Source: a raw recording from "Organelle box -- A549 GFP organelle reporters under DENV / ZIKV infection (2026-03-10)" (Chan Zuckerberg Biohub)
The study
Live human A549 lung adenocarcinoma cells, each well carrying one GFP-tagged organelle marker, are imaged in 3D every 6 h on a spinning-disk confocal in two uninfected wells, a Dengue-infected well and a Zika-infected well.

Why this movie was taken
It is one field of many in a systematic collection, not chosen for what it shows, and may be uneventful. It is an uninfected control (well B1) for comparison with infected wells carrying the same marker. Left: GFP-tagged NPM1, a nucleolus marker, as a maximum projection that may not span the cells' whole depth; it is reduced in size and shown with gamma 0.7 and fixed contrast, and the brightest parts can saturate. Right: label-free phase reconstructed from brightfield, one plane of the same field. Scale 0.353 µm per pixel; no scale bar or clock is printed. There are only 4 frames, at 0, 6, 12 and 18 h after the first, so cells can move, divide or detach unseen between them. Bleaching, drift and focus are not corrected. The machine-predicted nucleus and membrane channels are not shown.

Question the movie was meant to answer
Without virus, what do the NPM1 signal and the cells' shape, number and position look like over 18 h, and do they change?

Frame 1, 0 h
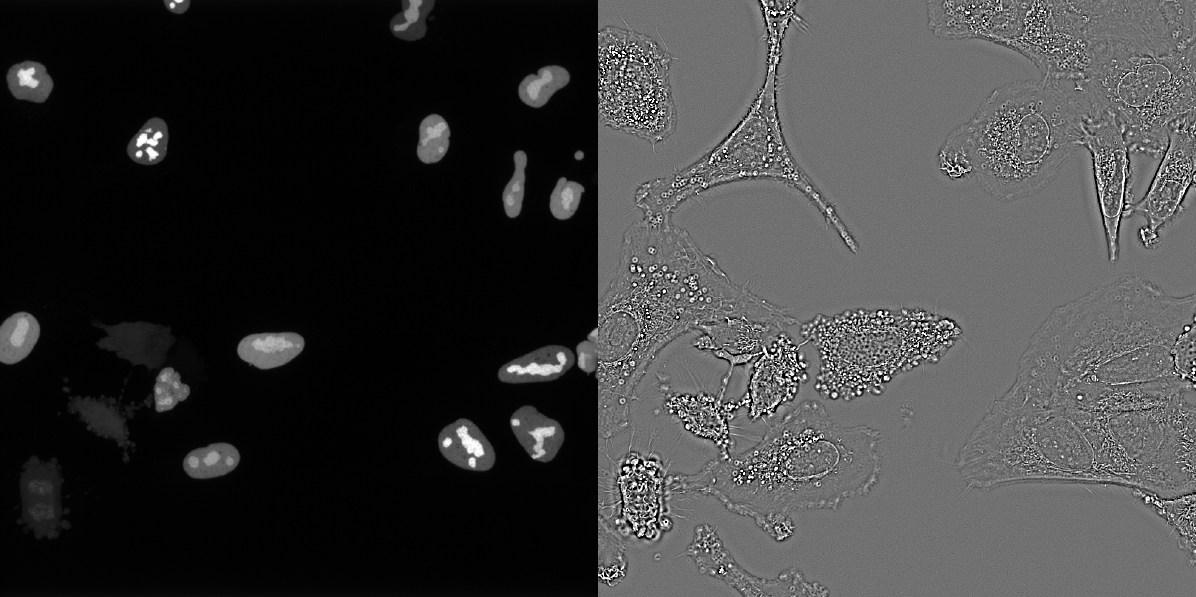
The nucleolus is where A549 cells make ribosomes, and tagged NPM1 marks its outer granular component, where pre-ribosomes mature. From other work, NPM1 is held in this liquid-like layer by binding rRNA and nucleolar proteins [PMC4786410], and its shift into the nucleoplasm is a hallmark of nucleolar stress [PMC5133708]. This virus-free well asks how much nucleoli, cell shape and cell number change over 18 h without infection.

The culture is sparse, with cells covering a little over half the field, and mixed: broad, flat cells share it with spindle-shaped and granular, compact ones. Most nuclei hold NPM1 in one to a few irregular, often elongated nucleoli, as expected of interphase cells. They fall into two classes. In a neighbouring trio and a few others, nucleoli are roughly five to six times brighter than the nucleoplasm; in the rest, only about twice. NPM1 signal per nuclear area is similar in both classes, so the difference looks more like partitioning than expression level, perhaps through cell state, clone or nucleolar stress. One nucleus is club-shaped, another is notched, and a round body nearby, about 3 µm across, may be a micronucleus.

One rough-edged, blebbing cell is dividing: it is elongated, its NPM1 is dim throughout, and two parallel brighter zones lie across it. That fits late mitosis, with NPM1 gathering at two separated chromosome sets. Two other shrunken cells carry faint signal throughout the cell body without such zones, suggesting low marker expression, autofluorescence or poor health.

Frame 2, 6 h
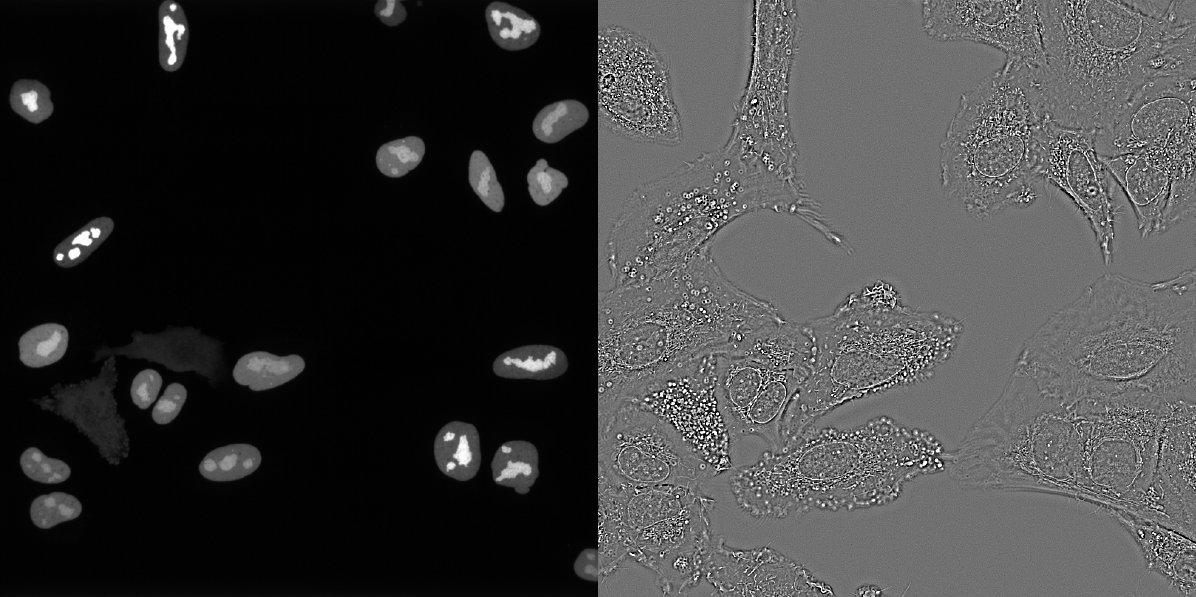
The well is proliferating and spreading. The dividing cell has given way to two neighbouring nuclei with small, pale nucleoli in flatter cytoplasm, very probably its daughters. From other work, Cdk1 represses rRNA synthesis in mitosis [PMC4449194] and NPM1 leaves the disassembling nucleolus; nucleoli re-form in early G1. Both daughters hold NPM1 at about twice the nucleoplasmic level. The lobed nucleus nearby is replaced by two adjacent nuclei, apparently within one cell outline and of the same pale class as the lobed one. These may be overlapping daughters that have separated, or a binucleate cell; division was not seen.

Two other cells still have weak, cell-wide signal without a distinct nucleus. Their persistence argues against mitosis, and as they have spread rather than disintegrated, autofluorescence or low marker expression fits better than death.

The spindle-shaped cell has broadened. Two elongated nuclei with intense nucleoli now lie in this region, where there had been one plus another cut by the field edge. Either could be the spindle cell's, and each would mean a shift of roughly 40 µm, so its nucleus cannot be assigned. The trio keeps intense nucleoli in dim nucleoplasm, so partitioning appears cell-specific and lasting. The club-shaped nucleus is now oval, probably through relaxed confinement. The possible micronucleus is no longer separate, while the notched nucleus now carries a rounded bud.

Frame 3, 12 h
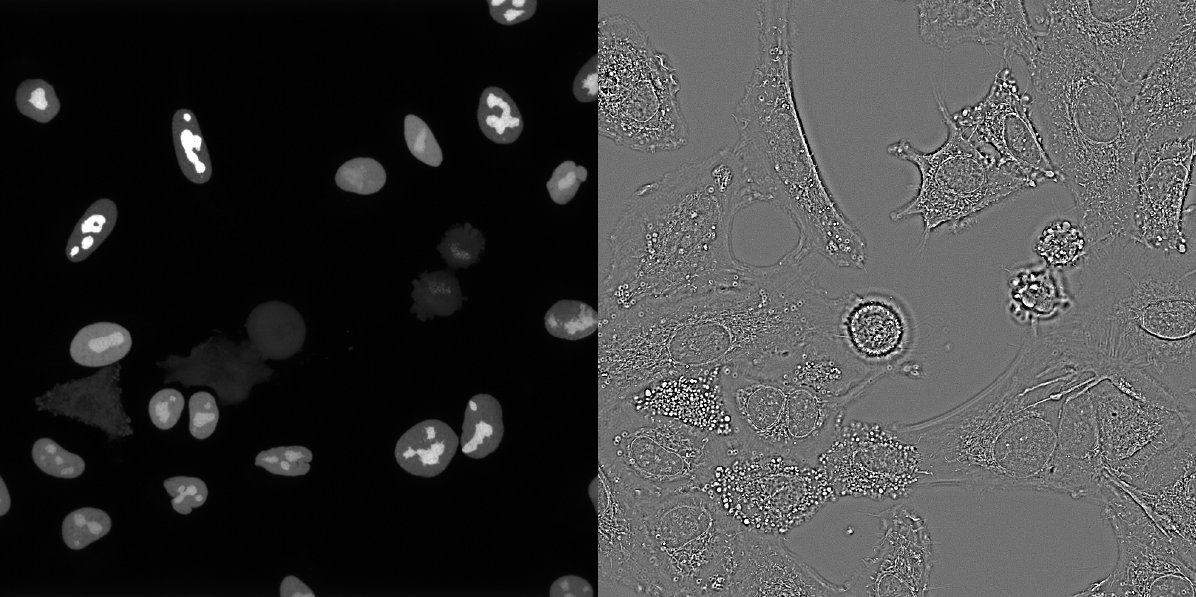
The culture is still cycling, and two stages of NPM1 redistribution are now visible. One cell has rounded up to about 20 µm across, with dim NPM1 spread evenly through it and no nucleolus, as expected of mitosis before chromosome separation. It probably came from the flat cell whose large nucleus lay here at 6 h. Nearby, a touching pair of round, blebbing cells each carries a speckled band of NPM1 in a dim cell body. They are probably late-mitotic sisters. From other work, NPM1 coats mitotic chromosomes, and prenucleolar bodies assemble on that surface [PMC4032110], which would give such a band.

Another granular-edged cell that had one nucleus is replaced by two such cells with smaller, notched or lobed nuclei, so it probably divided unseen. Both keep the pale nucleoli of the earlier nucleus, which hints that partitioning class passes to daughters. The earlier paired nuclei have each enlarged by about a quarter but remain side by side, leaving binucleation possible.

Two cells have migrated into open space. In one, the nucleolus now barely stands out, at about 1.5 times the nucleoplasm against about 2 before; approaching mitosis or nucleolar stress could explain this. The other has hardly changed. Both faint, spread cells persist, again unlike mitosis, and cells now cover about three-quarters of the field.

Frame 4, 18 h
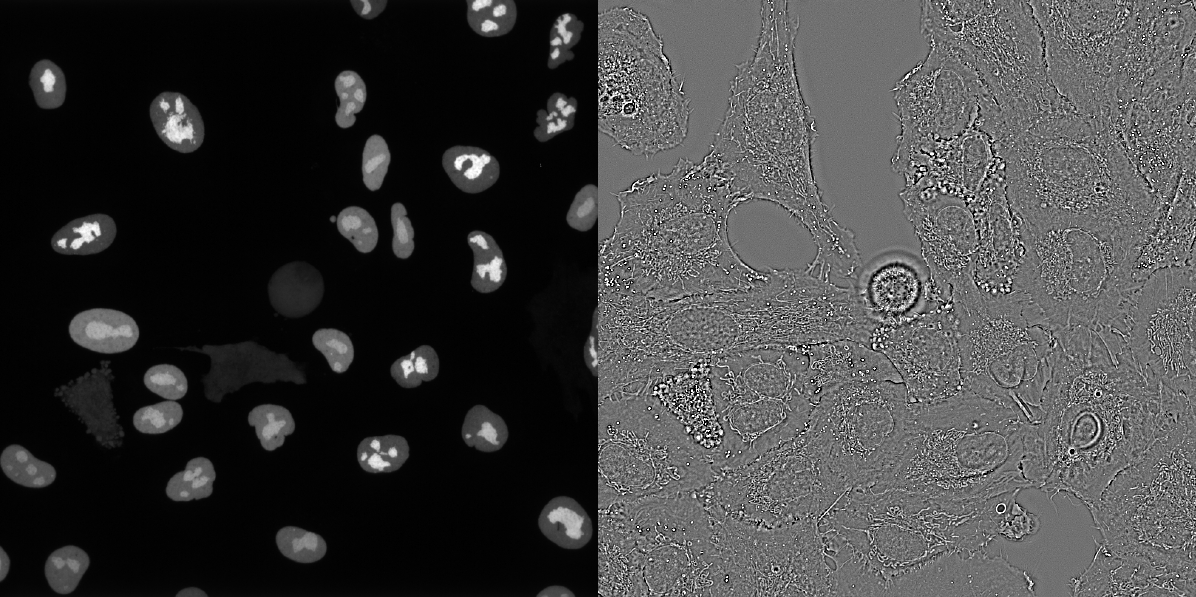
The uninfected culture completes at least one more division and covers about nine-tenths of the field, ending with more nuclei, although some may have entered from outside. The blebbing sisters are gone, and interphase nuclei with compact nucleoli occupy the surrounding area, consistent with NPM1 returning to rebuilt nucleoli in G1. Which nuclei are theirs is uncertain after 6 h. One nearby nucleus has a small NPM1-positive body beside it, probably a micronucleus from missegregation.

A round cell of similar size and brightness, with diffuse NPM1 and no nucleolus, sits within a cell's width of where one was at 12 h, now with a darker off-centre patch. If it is the same cell, mitosis has far outlasted the roughly one hour typical of cultured cells: arrest or death is possible, as is a second cell rounding up.

The trio has dispersed: its two adjacent large nuclei are replaced by several smaller ones, still with intense nucleoli, so an unseen division is likely. Four pale nuclei with distinct nucleoli cluster where the two migrating cells were. Division, of these cells or the blebbing pair, could supply them, which favours approaching mitosis over lasting stress for the faded nucleolus. The paired nuclei have turned together and stay adjacent, favouring binucleation. Both faint, spread cells persist, so this heterogeneity does not require virus.

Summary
NPM1 condenses with rRNA and proteins into the nucleolar granular component, where ribosomal subunits mature [PMC4786410]. From other work, it leaves the nucleolus in mitosis, partly coats the chromosomes [PMC4032110], and returns as nucleoli re-form in G1. The frames fit that cycle as separate snapshots, with no division followed continuously. At 0 h, most of a sparse, mixed population held NPM1 in interphase nucleoli, while one blebbing cell in late mitosis carried two parallel zones. By 6 h, two nuclei with small, pale nucleoli lay in its place. At 12 h, a round cell had NPM1 spread evenly through it, and a blebbing pair held speckled bands, probably late-mitotic sisters rebuilding nucleoli. By 18 h the pair was gone, interphase nuclei occupied the area, and a trio with intense nucleoli had dispersed, probably with a division. Meanwhile, cells migrated, flattened and filled much of the open space. Nucleolar contrast fell into two classes throughout, and two faint, spread cells without distinct nuclear signal persisted.

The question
The movie answers partly. Without virus, most cells keep nucleolar NPM1 in every frame, and diffuse signal appears in rounded or blebbing, probably mitotic cells (0, 12 and 18 h) and in the faint, spread ones. NPM1-positive nuclei rise from roughly 16 at 0 h to about 20, 23 and 30 at 6, 12 and 18 h, counting those cut by the edge, and cell cover rises from a little under 60% to about 90%. Division explains some of this, but immigration contributes an unknown share. Cells change shape and position in every interval: nuclei that can be matched shift by a median of about 8, 12 and 10 µm, uncorrected for drift. Six-hour gaps hide lineages and deaths, projection limits intensity comparisons and saturation clips only the brightest nucleoli, and one field cannot represent the well or show what infection changes.

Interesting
1. A round cell with diffuse NPM1 and no nucleolus appears in nearly the same place at 12 and 18 h, with similar size and brightness. If it is one cell, it could be arrested in mitosis or dying; two successive mitoses remain possible. In another uninfected field, a similar round cell was present in only one frame, as normal mitosis would predict. Confidence is low. Imaging every 5–10 minutes with a chromatin marker and a caspase reporter would decide.

2. Neighbouring cells differ in NPM1 partitioning: nucleoli are about four to seven times brighter than nucleoplasm in some, and about twice as bright in others, with little overlap. Signal per nuclear area was similar at 0 h, so expression level alone is an unlikely cause, and probable sisters share a class, which favours clonal origin or a lasting cell state. rRNA output is untested. Unsaturated 3D ratios, combined with nascent-RNA labelling, total NPM1 staining and lineage tracking, would separate these.

3. Paired nuclei stay side by side from 6 to 18 h, and other nuclei are lobed or have small NPM1-positive bodies nearby. Failed cytokinesis and missegregation are possible. Confidence is moderate for binucleation and low for micronuclei. Membrane, DNA and lamin labels with frequent imaging would test both and give a virus-free baseline rate.

